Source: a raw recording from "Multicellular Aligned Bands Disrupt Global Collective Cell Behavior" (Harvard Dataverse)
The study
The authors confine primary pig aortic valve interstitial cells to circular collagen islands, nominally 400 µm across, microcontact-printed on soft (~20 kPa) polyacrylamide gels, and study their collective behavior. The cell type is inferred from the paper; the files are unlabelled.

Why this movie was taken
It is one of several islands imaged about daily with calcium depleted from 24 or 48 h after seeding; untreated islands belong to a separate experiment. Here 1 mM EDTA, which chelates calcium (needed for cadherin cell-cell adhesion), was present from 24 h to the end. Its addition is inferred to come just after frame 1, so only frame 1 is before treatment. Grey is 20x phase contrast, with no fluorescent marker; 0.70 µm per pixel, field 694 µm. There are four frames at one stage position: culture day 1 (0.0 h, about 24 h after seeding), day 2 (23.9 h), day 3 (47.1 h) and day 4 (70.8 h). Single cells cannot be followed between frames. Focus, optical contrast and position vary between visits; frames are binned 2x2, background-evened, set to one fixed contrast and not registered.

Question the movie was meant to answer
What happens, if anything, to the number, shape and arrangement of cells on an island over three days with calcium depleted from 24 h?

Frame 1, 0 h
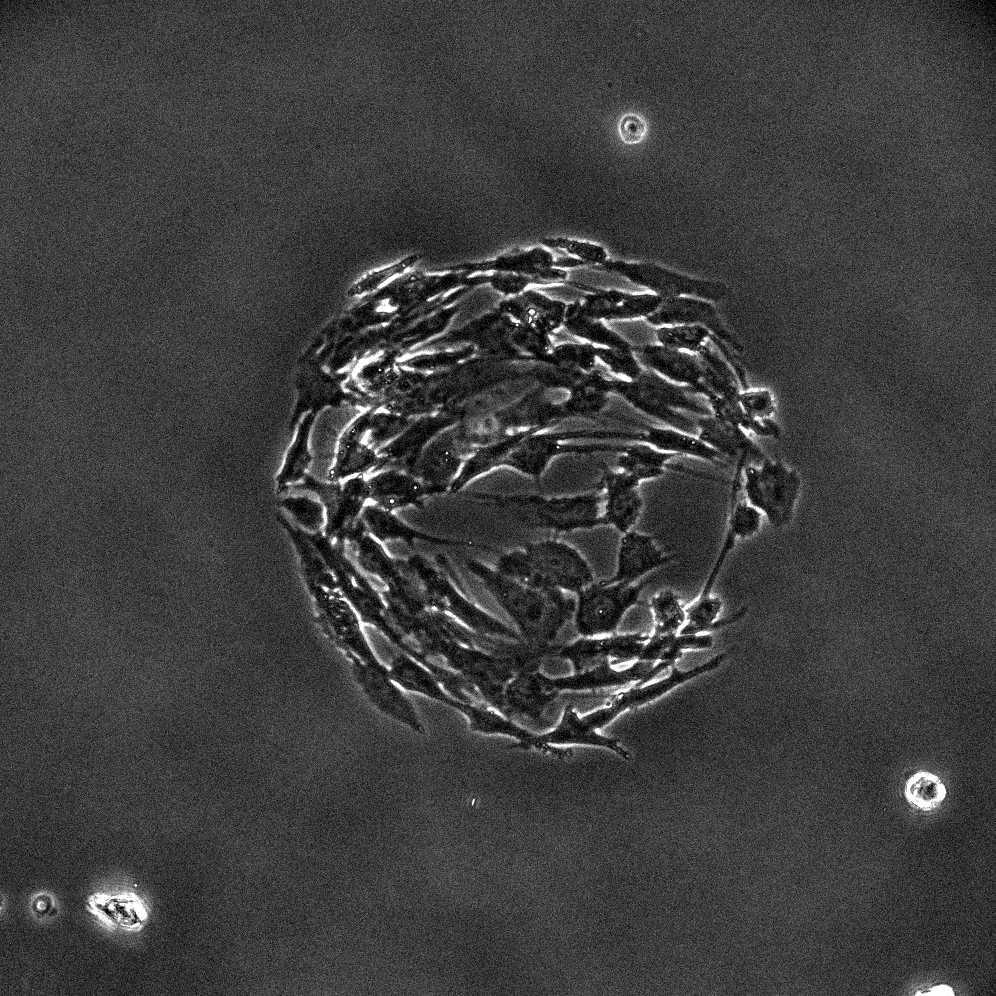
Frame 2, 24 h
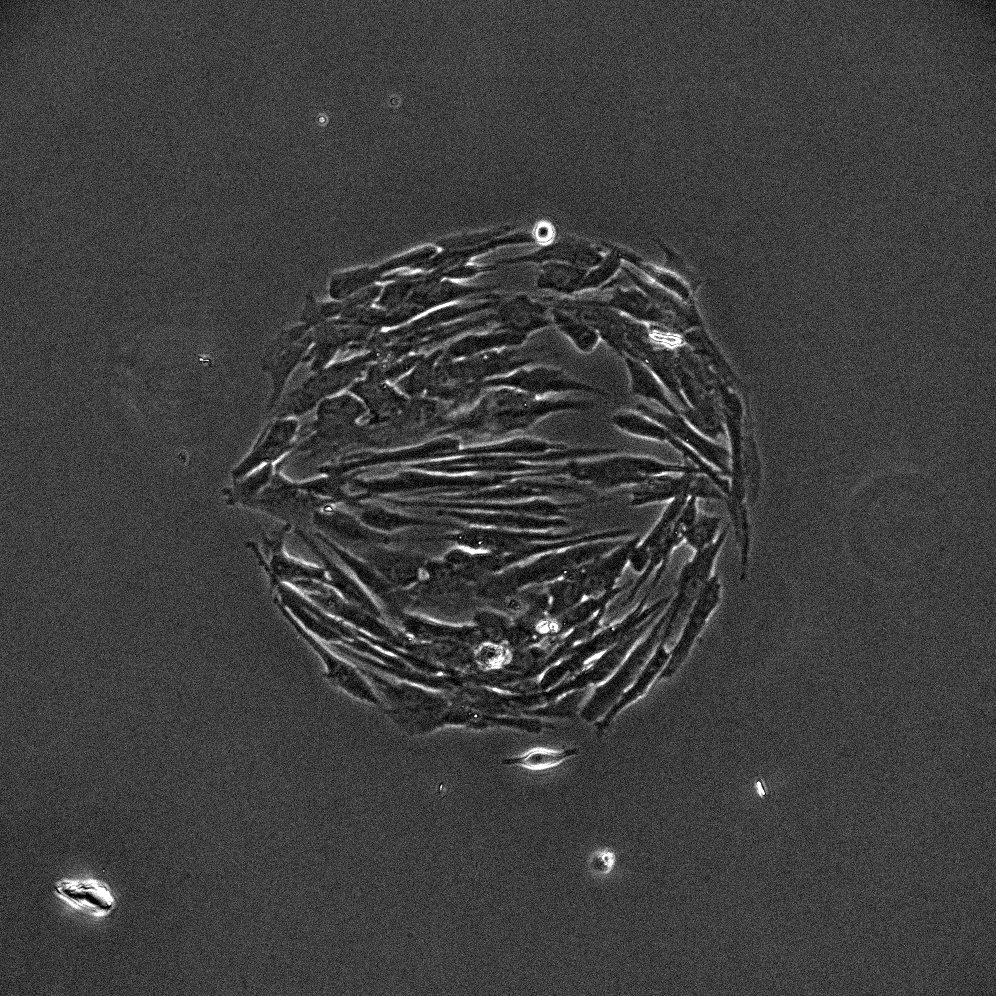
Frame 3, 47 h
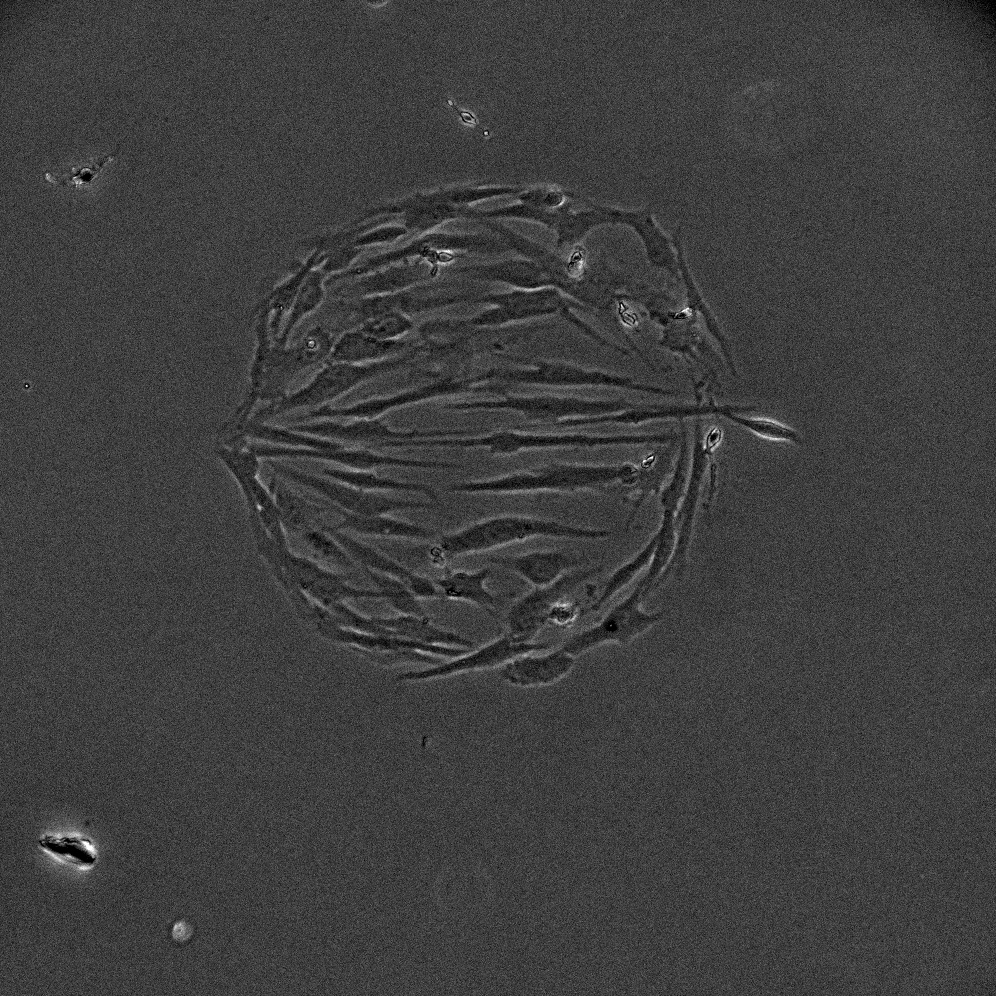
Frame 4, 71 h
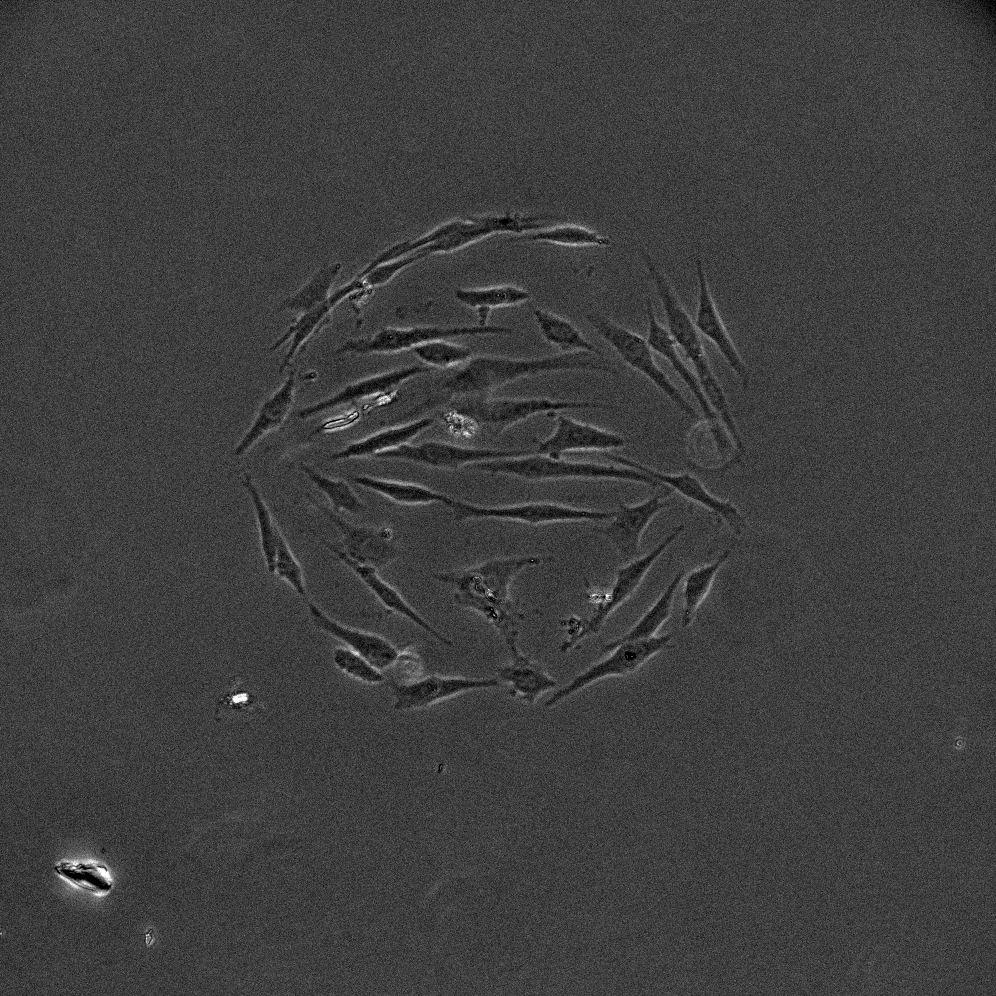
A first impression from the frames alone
Alignment tightens while cells are being lost. Between 24 and 47 h the cells become visibly sparser and bare collagen widens, yet the survivors lie more strictly along one axis. Crowding-driven nematic ordering would normally be expected to weaken as density falls. Selective loss of misaligned or polygonal cells, elongation of survivors into freed space, or guidance by aligned matrix could each do this.

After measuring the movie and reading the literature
Thinning cells keep their alignment; tightening is unproven
On a calcium-depleted patch of heart-valve cells, many cells are lost between one and two days of treatment while the rest keep a shared direction; the picture looks more orderly, in this and three sister patches, but cells traced one by one in this patch are no better aligned than before.

The claim needs cell axes that become more parallel as cells are lost. That test came out against it where I could run it. In the main island, axes traced by eye in the centre give order 0.951 (26 cells), then 0.939 (18) and 0.950 (13) at 24, 47 and 71 h. In the flank ring they give 0.56 (34) then 0.53 (29), with an interval for the change of -0.27 to +0.19. Random removal of cells accounts for both. The tracing was unblinded and in 1 of 4 early-EDTA islands; blind segmentation, tracking and untreated controls are missing.

What is seen is the loss of cells and a persisting direction. Central cover falls from 0.87 (0.77 when contrast is matched) to 0.65 and then 0.53. The central axis moves by no more than 8 degrees from 24 to 71 h in 4 of 4 islands, and was already close to that direction before EDTA; it differs between islands, so it is not imposed by the camera.

Image order does rise from 24 to 47 h in 4 of 4 islands, by 0.04-0.08 in the centre and 0.03-0.14 in a wider disc. Paired intervals exclude zero in 1 and 2 of 4; pooled changes are +0.059 (0.005 to 0.116) and +0.089 (0.043 to 0.132). In the main island it exceeds random patch removal, is not made by contrast or centring, and lies at the flanks, one third in patches that were disordered at 24 h. A structure tensor also sees cell borders and halos, which run across the axis in crowded patches and go when cells separate, so this rise need not mean that cells turned. A dark-ridge measure still rises, which keeps modest real tightening possible, at about 30%.

The link with thinning is weak. One late-EDTA island becomes more ordered without thinning and another loses order as a hole opens. With further thinning by 71 h, order falls clearly in 1 of 4 islands and holds or rises in others. Ordering before 24 h is larger only in the centre, not in the wider disc.

The best account is that confined spindle cells keep an axis they already have when neighbours leave. Selective loss, elongation, matrix guidance and any role of EDTA are untested. The source paper could not be opened; its record concerns aligned bands and calcium depletion. The nearest opened paper, PMC8478414, shows chelator-treated fibroblasts on circular patterns aligned along the boundary. What remains as new is small and unproven.

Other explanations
1. True modest tightening of cell axes: about 30%. For: image order 4 of 4, pooled interval above zero; exceeds random patch removal in the main island. Against: traced axes show none in centre (26 to 18) or flank (34 to 29). Needs blind segmentation and tracing in all islands; not done.
2. Selective loss of misaligned or polygonal cells: about 25%, overlapping. For: disordered blocks improve 0.43 to 0.74. Against: central and flank traced axes match random removal. Single cells cannot be followed, so not separable.
3. Elongation of survivors: about 15%. Centre length 68 to 67 um; flank 51 to 57 and 42 to 59 um by eye, no error estimated, hence weak.
4. Guidance by aligned matrix: about 15%, no matrix label, untested. For: stable axis.
5. Ordinary maturation unrelated to loss: about 40%, overlapping. For: 48B1_3 orders without thinning. Against: 48B1_7 does not.
6. Contrast, focus or centring alone: about 5-10%; controls leave S nearly unchanged, but focus itself cannot be matched.

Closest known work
Nearest opened: PMC8478414 (passages). Rat fibroblasts on circular patterns, EGTA at 24 h; at 48 h boundary cells are circumferentially aligned. Same: calcium chelation at 24 h of confined fibroblasts leaves aligned cells. Differs: rigid PDMS, boundary rather than central order, no order during progressive loss. Left as new: only the time course of order during thinning, which is not shown at cell level here.
PMC8169656 (opened, passages): cardiomyocyte alignment rises with cover on one biomimetic pattern, partly through N-cadherin, but is independent of density on line patterns. Differs: imposed patterns, other cell type.
PMC11234378 (abstract only): confinement promotes nematic alignment of spindle cells in fly embryos.
PMC10878985 (abstract only): keloid fibroblast alignment initiates matrix patterning.
PMC10334361 (source): not openable.

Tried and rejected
My first draft said the gain at the flanks was real tidying of cells; flank tracing did not support this, so the claim was narrowed and the measurement account raised. The draft also said most ordering occurs in the first day and that order falls again by 71 h: the first fails in r<0.7R when pooled, and the second is clear in 1 of 4 islands (main -0.13, r<0.5R); the others change by -0.05, +0.01, +0.04, and in r<0.7R two rise by about 0.1. Island fits distorted by debris or holes were recentred by hand in three movies. First script printed nothing and was rerun. Two A2 late-EDTA islands were not opened (limit). All ten searches were used.
PROCESSING: each frame is a single exposure, so projection or time averaging cannot be the cause. Binning, background division and fixed contrast were applied to all frames; structure-tensor smoothing and thresholds could favour long isolated edges over crowded borders, which is rival to real tightening and not excluded. Selection of four early-EDTA islands by the archive is also possible.

